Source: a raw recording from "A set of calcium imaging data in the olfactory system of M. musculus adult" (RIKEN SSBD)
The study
In vivo two-photon GCaMP imaging of the adult mouse olfactory system, from sensory neurons to mitral/tufted cells, made to compare activity during nasal airflow (natural breathing, artificial sniffing or continuous flow) and during odors at several dilutions.

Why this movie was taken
It is one recording of many, an odor trial with benzaldehyde 1:100 (dilution inferred from the file name) in a living tracheotomized mouse, with artificial sniffing, one cycle per 0.6 s (inferred). GCaMP3 reports calcium in mitral/tufted cells (dendrites in glomeruli, inferred). Both panels show the same 509 x 509 µm field, 1.99 µm per pixel. Left: fluorescence, fixed contrast. Right: dF/F against the mean of 48-53 s; black no change, red +30%, yellow +80%, white +150% or more, blue -25%, cyan -50%. 88 frames, 0.429 s apart, cover 39.9-77.3 s of an 81 s recording. Stimulus times are not recorded; onset near 55 s is inferred from other trials, offset unknown. Frames are 3-frame running means, spatially smoothed, without motion, bleaching or detector-offset correction. Single sniffs cannot be resolved; fast flicker or banding may be aliasing.

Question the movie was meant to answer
Does mitral/tufted cell fluorescence change around the odor period, and if so where, in which direction and for how long?

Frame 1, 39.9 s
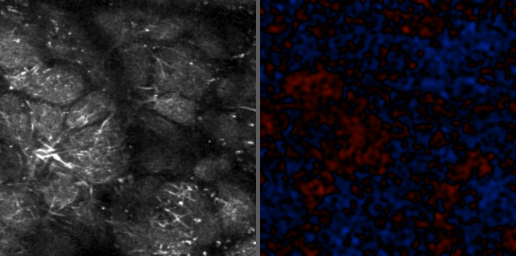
The mitral and tufted cells, the output neurons of the olfactory bulb, are seen here where their apical dendrites branch inside glomeruli. In mice, sensory neurons expressing the same odorant receptor converge on a glomerulus and release glutamate onto these tufts, while local interneurons shape the response by inhibition. GCaMP3 brightens as dendritic calcium rises, so it reports excitation, whereas dimming could mean that ongoing activity is being suppressed. The labelled tufts form rounded patches, roughly 50 to 100 µm across, with thick dendrites fanning into some of them. The darker gaps between probably hold unlabelled periglomerular cells, glia and blood vessels.

Artificial sniffing drives air through the nose, and because sensory neurons can also respond to airflow pressure, the bulb need not be silent before odor. Benzaldehyde will test which glomeruli are excited or suppressed against that background, and for how long.

For now the network is in its pre-odor state, about 15 s before the inferred onset. Calcium sits slightly above the later reference in several glomerulus-sized patches, and slightly below it elsewhere. This patchiness suggests weak, glomerulus-specific fluctuation, perhaps sniff-driven or spontaneous, though slow drift or small tissue movement could contribute. No glomerulus shows a strong response.

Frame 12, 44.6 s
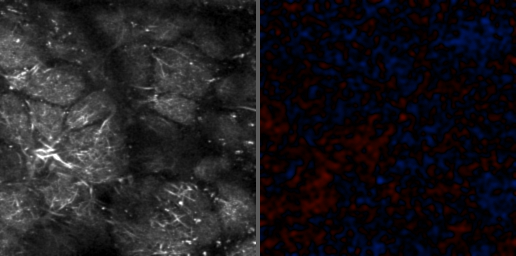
The mitral and tufted tufts remain in their pre-odor state, with calcium wavering weakly around baseline and no glomerulus entering a sustained response. The large glomerulus beside the thick bright dendrites goes from slightly above reference to slightly below it within about a second, then is weakly above it again by 44.6 s. Other glomeruli rise and fade at different moments, so a uniform drift or bleaching cannot explain all of this.

Weak, uneven airflow drive to different glomeruli, or spontaneous network activity, could produce such a pattern. However, sampling every 0.429 s can turn a 0.6 s sniff cycle into a false rhythm of about 1.5 s, and slight tissue movement would add to it, so these swings do not give the true timing of activity. The slightly low signal around the upper-right glomeruli is more persistent, but too small to call inhibition. An odor response will have to outlast and exceed this flicker.

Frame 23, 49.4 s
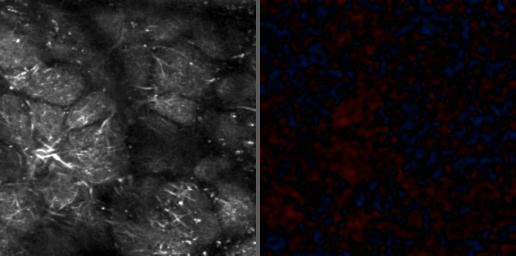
The mitral and tufted cells are still at their pre-odor baseline, but one fluctuation follows the outline of a single glomerulus. The tufts of the large upper-right glomerulus dim together at 45.5-46.3 s, to about 7% below reference, and are back near it by 47.6 s. Sister cells in a glomerulus share sensory input and local inhibition, so a brief loss of drive or a pulse of periglomerular inhibition could lower their calcium together. Aliased sniff-locked activity could look similar, so this is not evidence of suppression. The trough deepens a weak low that has been present there, unevenly, since the start and lifts only as the reference window approaches, so slow drift may contribute.

Elsewhere, a glomerulus at the top edge brightens briefly near 47.6 s, and the glomeruli above the thick dendrites move from slightly below to slightly above reference by 49.4 s. The quieter last frames fall inside the reference window, so their closeness to zero is partly built in and does not show that the network has calmed.

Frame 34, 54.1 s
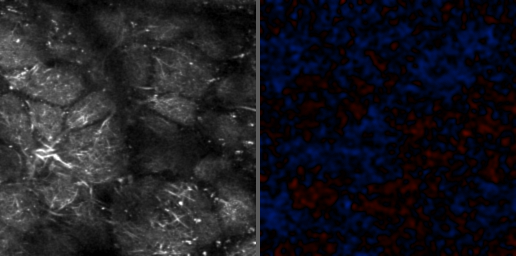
The mitral and tufted cells remain in their pre-odor state, and their weak calcium fluctuations are still organized by glomerulus. The tufts of the glomerulus at the lower right edge go from slightly above reference at 50.2 s to slightly below it at 51.9-52.4 s. They recover by 53.2 s, as the large neighbouring glomerulus with coarse bright dendrites dims instead. Part of this flicker is rhythmic: so far the large glomerulus beside the thick dendrites and the one between the upper-left and wedge-shaped glomeruli have waxed and waned about every 1.5 s, the false period a 0.6 s sniff takes on at this frame rate, while the dark tissue hardly does. This fits sniff-driven activity in some glomeruli but not others, and frame averaging makes it look several times weaker than it is.

By 53.2-54.1 s weak dimming is more widespread, including the large glomerulus beside the thick dendrites and, at 54.1 s, the upper-right one, while the small glomerulus below the thick dendrites is slightly above reference. The reference window has just ended, so drift or bleaching may now show more clearly. The dips are no larger than earlier flicker and precede the inferred onset, so they are not evidence of odor-evoked suppression.

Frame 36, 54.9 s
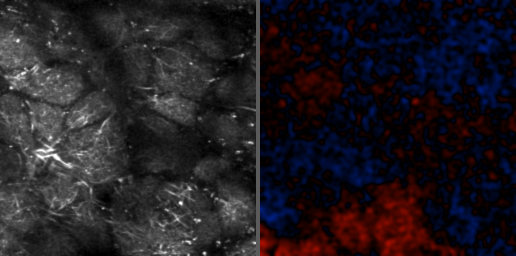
The mitral and tufted cells along the lower edge now show their first rise clearly above the earlier flicker, probably the start of the benzaldehyde response. At 54.5 s they differ little from baseline. By 54.9 s calcium has climbed to roughly 10-15% above reference, nearly 20% at the lower-left corner, in the dim, left part of the large lower glomerular area, in the dark tissue beside it and along the lower-left edge. The part with coarse bright dendrites stays near or slightly below reference, so the dim part may be a separate glomerulus.

The likely cause is glutamate from sensory neurons whose receptors bind benzaldehyde. The rise matches the inferred onset, but the three-frame averaging could make it appear up to one frame early, and it must persist to be convincing. Of two repeat trials of this field, one shows a weak rise along the same edge at this moment and the other does not, so the apparent onset shifts by about a frame.

The glomerulus between the upper-left and wedge-shaped ones is weakly above reference, by about 5%. The upper-right glomerulus and the one beside the thick dendrites remain slightly low, as they were before the rise, so this is not yet odor-evoked inhibition.

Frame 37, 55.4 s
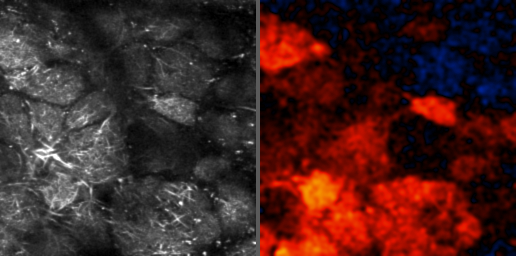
The mitral and tufted cells have now entered a broad odor response, confirming that the lower-edge rise was its beginning. Within one frame, the small glomerulus below the thick dendrites goes from near baseline to about 55% above reference. The upper-left edge glomerulus and the compact one right of centre reach roughly 30%. The dendrites stay in place and the rises follow glomerular outlines, which fits benzaldehyde recruiting several receptor types, each exciting its own set of tufts, rather than a focus shift.

The large glomerulus beside the thick dendrites reverses from slightly low to about 20% above, so its earlier dip was not odor inhibition. The part with coarse bright dendrites has also risen, weakening my case for a separate glomerulus; it may simply have responded later, though frame averaging blurs such short delays. The glomerulus between the upper-left and wedge-shaped ones rises weakly, to about 10%, little more than its surroundings.

The upper-right glomerulus stays slightly low, probably lacking a strongly benzaldehyde-sensitive input. Local inhibition could contribute, but the dip predates the response.

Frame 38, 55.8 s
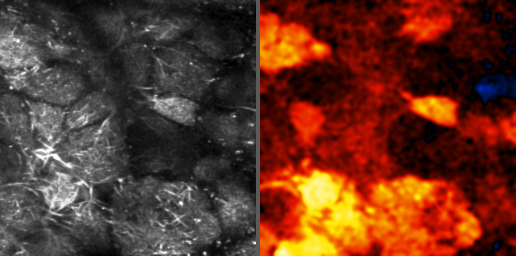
The mitral and tufted cells are still climbing into the benzaldehyde response, and two more glomeruli have joined. The small glomerulus below the thick dendrites and the lower-edge tufts reach about 90-110% above reference; the compact glomerulus right of centre, the upper-left one and much of the large lower area reach roughly 50-60%. The top-edge glomerulus and the wedge-shaped one just above the thick dendrites, both weak at 55.4 s, now stand out at about 35%. These may receive less sensitive or slower inputs, although frame averaging and GCaMP3's slow kinetics stretch the rise and blur its order.

The glomerulus between the upper-left and wedge-shaped ones has already turned back, from about 10% to 5% above reference, while both neighbours climb. The large glomerulus beside the thick dendrites holds near 20%, so not every tuft is still climbing; weaker input or local inhibition could limit it. The upper-right glomerulus returns to about baseline, so its dip was not sustained suppression. Only a patch at the right edge stays slightly low. The faint rise between glomeruli could be scattered or out-of-focus fluorescence.

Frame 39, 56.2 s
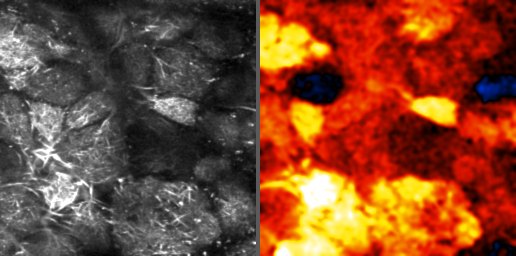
The mitral and tufted cells are still climbing into the benzaldehyde response, and one glomerulus has begun to move the other way. The small glomerulus below the thick dendrites approaches 150% above reference, the upper-left and compact ones reach roughly 90-100%, and the wedge-shaped one more than doubles its rise to about 80%. Calcium also rises along a thin process leaving the compact glomerulus, probably a dendrite of one of its cells.

Between the upper-left and wedge-shaped glomeruli, the tufts of one glomerulus fall slightly below reference, within their own outline, continuing a decline from about 10% above at 55.4 s and 5% at 55.8 s. Scattered light from active neighbours would brighten them, so the dip probably reflects reduced calcium, perhaps because interneurons recruited by those neighbours inhibit them or because their own sensory drive drops. It is still small and must persist. The right-edge patch remains low, but was so before.

The upper-right glomerulus is now about 20% above reference, no more than the diffuse rise around it, so direct excitation there is uncertain.

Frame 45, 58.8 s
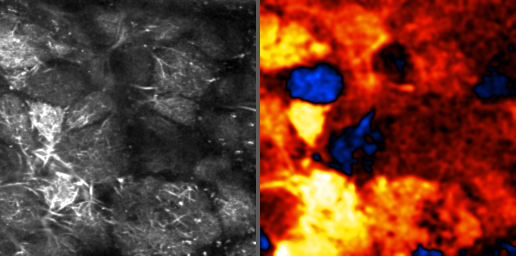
The mitral and tufted cells now diverge by glomerulus: some stay excited, some lose their response, and others are suppressed. The glomerulus between the upper-left and wedge-shaped ones deepens to nearly 20% below reference by 57.1 s and stays there, so the dip at 56.2 s was the start of sustained suppression. Tufts at the lower-left corner swing from nearly 50% above reference at 55.8 s to about 15% below by 58.0 s. The large glomerulus beside the thick dendrites drops from about 20% above to near baseline by 57.1 s, then averages only about 4% below, so it loses its early excitation without clear suppression. Periglomerular or other local inhibition could do this; but in other mice, suppressed mitral/tufted calcium was nearly always accompanied by reduced glutamate input (PMC8059884), so weaker sensory drive is at least as plausible.

The compact glomerulus falls from about 100% to the surrounding level by 58.8 s, and the top-edge one also fades. The wedge-shaped glomerulus meanwhile climbs to about 110-120%, so odor ending cannot simply explain the decay; receptor adaptation or feedback inhibition could. The tufts below the thick dendrites remain at about 105-135%. Just left of the upper-right glomerulus, a small one sinks to about baseline only after 58.0 s, too recently to call suppression.

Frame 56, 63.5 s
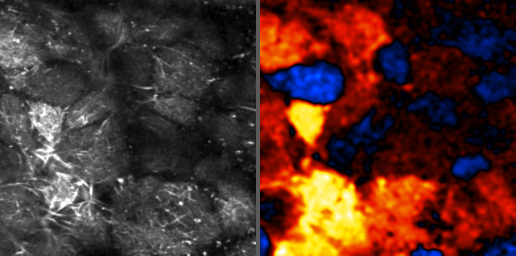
The mitral and tufted network is settling into a slower phase, with excitation declining unevenly and suppression appearing in more glomeruli. The tufts just left of the upper-right glomerulus are below reference by 60.5 s and stay about 10% low, so the drop I left open is sustained suppression. The small round glomerulus above the lower-right group crosses below reference at about 60.5-61 s and deepens to about 10% below. The compact glomerulus, excited earlier, and tufts near the upper-right corner fall slightly below reference from about 61.4 s. In the wedge's neighbour, about 20% low, the 1.5 s waxing and waning seen before odor has almost vanished, as expected if ongoing sniff-driven activity has been lost.

The late dips could reflect lateral inhibition or reduced sensory drive. However, the diffuse signal fades at the same time and may be unmasking earlier suppression, and drift could contribute to the shallowest dips.

The upper-left glomerulus falls to about 40-45%, while the wedge-shaped one still holds near 95% and the tufts below the thick dendrites near 100-110%. Their persistence gives no sign of abrupt odor offset; gradual receptor adaptation or feedback inhibition would fit the decline.

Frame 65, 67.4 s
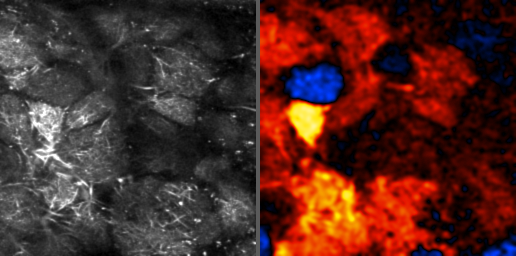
The mitral and tufted network leaves its slow plateau and changes abruptly in a way that suggests benzaldehyde has been withdrawn. Until 66.6 s the pattern mostly holds, apart from weak flicker on the right side. By 67.4 s the compact glomerulus has swung from about 7% below reference to 20-25% above it, its neighbouring process has brightened, and the upper-right glomerulus has risen from about 5% to nearly 20%. The small round glomerulus above the lower-right group goes from over 10% below to slightly above reference, and the one left of the upper-right glomerulus partly recovers.

Meanwhile, the tufts below the thick dendrites fall from about 90-100% to roughly 60%. Weaker sensory drive could lower their calcium while releasing others from lateral inhibition, and the overshoot may be rebound. The same glomeruli change in the same directions at this moment in two repeat trials of the field, so a scheduled stimulus change is far likelier than chance movement or drift.

Recovery is not universal: the wedge-shaped glomerulus stays near 100%, and its suppressed neighbour about 20% low.

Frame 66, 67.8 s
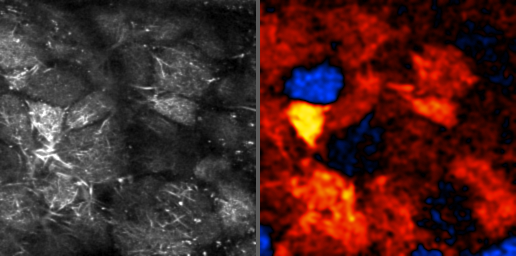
The mitral and tufted network keeps moving away from its odor pattern, which strengthens the case for benzaldehyde withdrawal. The small round glomerulus above the lower-right group, over 10% below reference late in the odor and slightly raised at 67.4 s, overshoots to about 20-25% above, and the bright-dendrite glomerulus at the lower right edge rises with it. The compact glomerulus climbs further, to roughly 40%, while the tufts left of the upper-right glomerulus go from slightly below to slightly above reference. Release from local inhibition with rebound firing could explain these rises, as could restored airflow drive.

Excited tufts decline meanwhile: those below the thick dendrites to about 40%, the large lower area to about 20%, with its coarse-dendrite part back at about baseline. The wedge-shaped glomerulus now begins to fall too, from about 100% to 85%, so its drive is also ending, only later or more slowly. Its suppressed neighbour does not change, suggesting slower circuit or input recovery there. The large glomerulus beside the thick dendrites slips only from just above to just below reference. Averaged frames overlap, so this step is not independent of the last, but repeat trials show it too.

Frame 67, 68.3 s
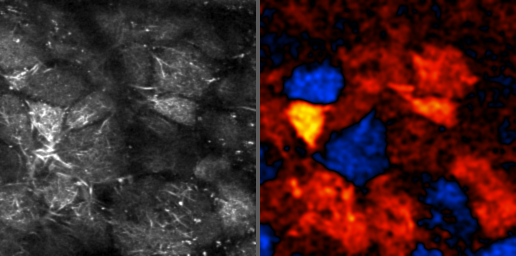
The mitral and tufted network continues its glomerulus-specific shift after probable benzaldehyde withdrawal, with excited tufts losing calcium and one large glomerulus falling clearly below reference. The tufts of the large glomerulus beside the thick dendrites drop together from about baseline to 10-15% below, lower than their level near reference during most of the odor period. This is therefore a new dimming that follows withdrawal, not a return to odor suppression. The coarse-dendrite part of the large lower area dips similarly, most in its upper part. Lost sensory drive or delayed inhibition could explain this, so release from inhibition cannot be the rule across the network.

The upper-left glomerulus falls from about 20% above reference to near baseline, and the tufts below the thick dendrites decline to about 30%, as expected if their odor drive is ending. The compact, upper-right and small round glomeruli stay raised without climbing much further, and the one left of the upper-right glomerulus rises to about 15%; rebound or restored airflow drive remains possible. The wedge-shaped glomerulus continues down, to about 70%, while its neighbour stays suppressed, so recovery there lags.

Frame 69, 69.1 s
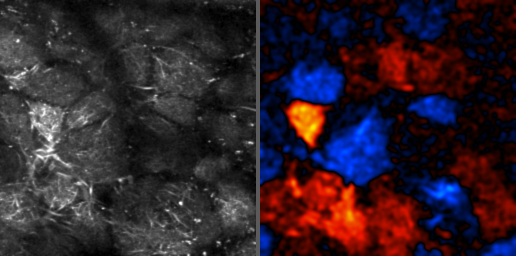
The mitral and tufted cells quickly lose the calcium rise that followed probable benzaldehyde withdrawal. The compact glomerulus falls from about 40% above reference at 68.3 s to under 10% at 68.7 s, then to about 17% below by 69.1 s, already deeper than late in the odor. The upper-right and small round glomeruli also decline, staying weakly raised. The rebound I considered was therefore brief, which argues against a steady restoration of airflow drive; a short off burst cut off by local inhibition could explain it. Its recurrence at the same time in two repeat trials argues against a chance sniff-aliasing effect.

The large glomerulus beside the thick dendrites deepens to about 20% below reference, and the upper coarse-dendrite tufts fall further still, so inhibition or lost sensory drive is plausible. Diffuse signal also drops, so part of this may be the loss of scattered light from excited neighbours.

Recovery is mixed elsewhere. The wedge-shaped glomerulus eases to about 60%, while its neighbour stays suppressed. The glomerulus left of the upper-right one, low during the odor, holds almost 20% above reference. Tufts just beside the small round glomerulus below the thick dendrites climb again, from about 28% to 45%, so lower-edge activity does not simply decay.

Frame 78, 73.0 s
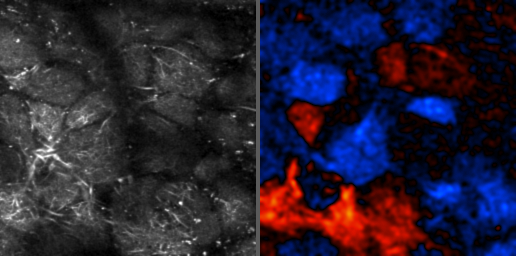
The mitral and tufted cells now show that excitation ends on a different schedule in each glomerulus. The wedge-shaped glomerulus, the slowest to recover, falls steadily from about 60% above reference to about 20%. The small round glomerulus below the thick dendrites loses its remaining rise and is slightly below reference by 72.6 s. The tufts bordering it peak again near 55% and are still about 45% up. Those at the lower-left edge climb from about 15% to 33%, more than they reached during the odor, and the lower-left corner rises from nearly 20% below to slightly above reference. What I grouped as "tufts below the thick dendrites" therefore holds at least two populations.

GCaMP3 decays in a fraction of a second (PMC4630588), so a decline over several seconds probably reflects lingering odor, persistent firing or slow calcium clearance; glutamate input can also return slowly to baseline after an odor (PMC8059884).

Low calcium also outlasts the probable withdrawal. The wedge's neighbour stays about 20% low, the large glomerulus beside the thick dendrites slightly less and the compact one nearly 25%, while the small round and bright-dendrite glomeruli at lower right slip about 10% and 20% below. The glomerulus left of the upper-right one instead stays weakly raised, reversing its odor-period suppression. Prolonged inhibition or reduced drive could explain the lows, though slow bleaching or drift may deepen them.

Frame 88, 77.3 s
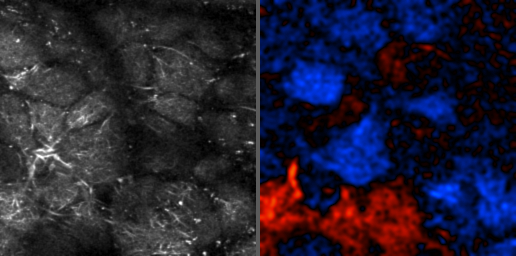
The mitral and tufted network is still returning toward baseline when the movie ends, about 10 s after probable benzaldehyde withdrawal. The wedge-shaped glomerulus completes its slow decay, from about 20% above reference to baseline by 76.0 s, and stays there. The tufts bordering the small round glomerulus below the thick dendrites fall from about 45% to 25%, while those at the lower-left edge hold near 30%. The large lower area flickers around 15%. Lingering odor or persistent firing could sustain this residual calcium. The lower-left corner, suppressed during the odor, now reaches 20% or more above reference, a late reversal.

Suppression also ends unevenly. The compact glomerulus recovers only from nearly 25% below reference to about 17%, as expected if inhibition is fading or drive returning. The wedge's neighbour and the bright-dendrite glomerulus at lower right stay about 20% below, and the large glomerulus beside the thick dendrites about 15%. Because the wedge and much of the right-hand tissue sit near baseline, uniform bleaching cannot explain these lows. The same glomeruli start near their full brightness in each of three trials yet end equally dim, so the dimming is reversible. Full recovery lies beyond these frames.

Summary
Mitral and tufted cells receive glutamate from sensory neurons in glomeruli, where each receptor type has its own channel, while interneurons inhibit locally. GCaMP3 in their dendritic tufts reports the resulting calcium. From 39.9 to 54.5 s these cells fluctuated weakly, some glomeruli with the 1.5 s rhythm expected from aliased sniffing. Excitation began along the lower edge at 54.9 s and spread within about a second, the small glomerulus below the thick dendrites approaching 150% above reference at 56.2 s. Responses then diverged. The wedge-shaped glomerulus stayed near 100%, the compact one faded by 58.8 s, and the wedge's neighbour, after rising about 10% at 55.4 s, fell nearly 20% below reference by 57.1 s. More glomeruli dipped by 60-63 s. At 67.4 s several changed abruptly, suggesting odor withdrawal after about 12 s; some rose briefly and fell back by 69.1 s, and the large glomerulus beside the thick dendrites dimmed about 20%. The wedge reached baseline by 76.0 s, but lower tufts stayed raised and several glomeruli low at 77.3 s.

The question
Yes, fluorescence changes in both directions. Excitation is clear: the 54.9-58.8 s frames show rises following glomerular outlines, far above the earlier flicker. It lasts a few seconds in the compact glomerulus, about 20 s in the wedge and beyond 77.3 s in lower tufts. Suppression is convincing in the wedge's neighbour, from 57.1 s to the end, and at the lower-left corner, from 58 s until about 71 s. The large glomerulus beside the thick dendrites is near reference for most of the odor period and clearly low only from 68.3 s. Two repeat trials reproduce these patterns, including the 67.4 s change, and brightness is restored at each start, so drift and bleaching cannot explain them. Stimulus times are unrecorded, so latency and offset are uncertain, and no odor-free trial was available to prove that benzaldehyde caused every change.

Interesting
1. The wedge's neighbour lies between two strongly excited glomeruli (58.8 s), and its 1.5 s rhythm nearly vanishes as it dims, in all three trials. The odor probably removes sniff-driven activity there. Lateral inhibition is possible, but elsewhere suppressed mitral/tufted calcium nearly always came with reduced glutamate input (PMC8059884). I am confident of the suppression, less of its cause; glutamate imaging on these tufts, with faster scans, would separate these.

2. The compact, upper-right and small round glomeruli rise together at 67.4-68.3 s, then fade, in every trial. This is probably an off response, known in nearby juxtaglomerular neurons (PMC3578271), but a valve-linked airflow change could produce it. Recorded valve and airflow times, plus blank trials, would test it.

3. The lower-left-edge glomerulus is only weakly raised at 58.8 s but about 30% up at 77.3 s, along with an adjoining dendrite-like process. The late rise repeats across trials, so I am confident of it but not of its cause, perhaps disinhibition; varied odor durations would test it.

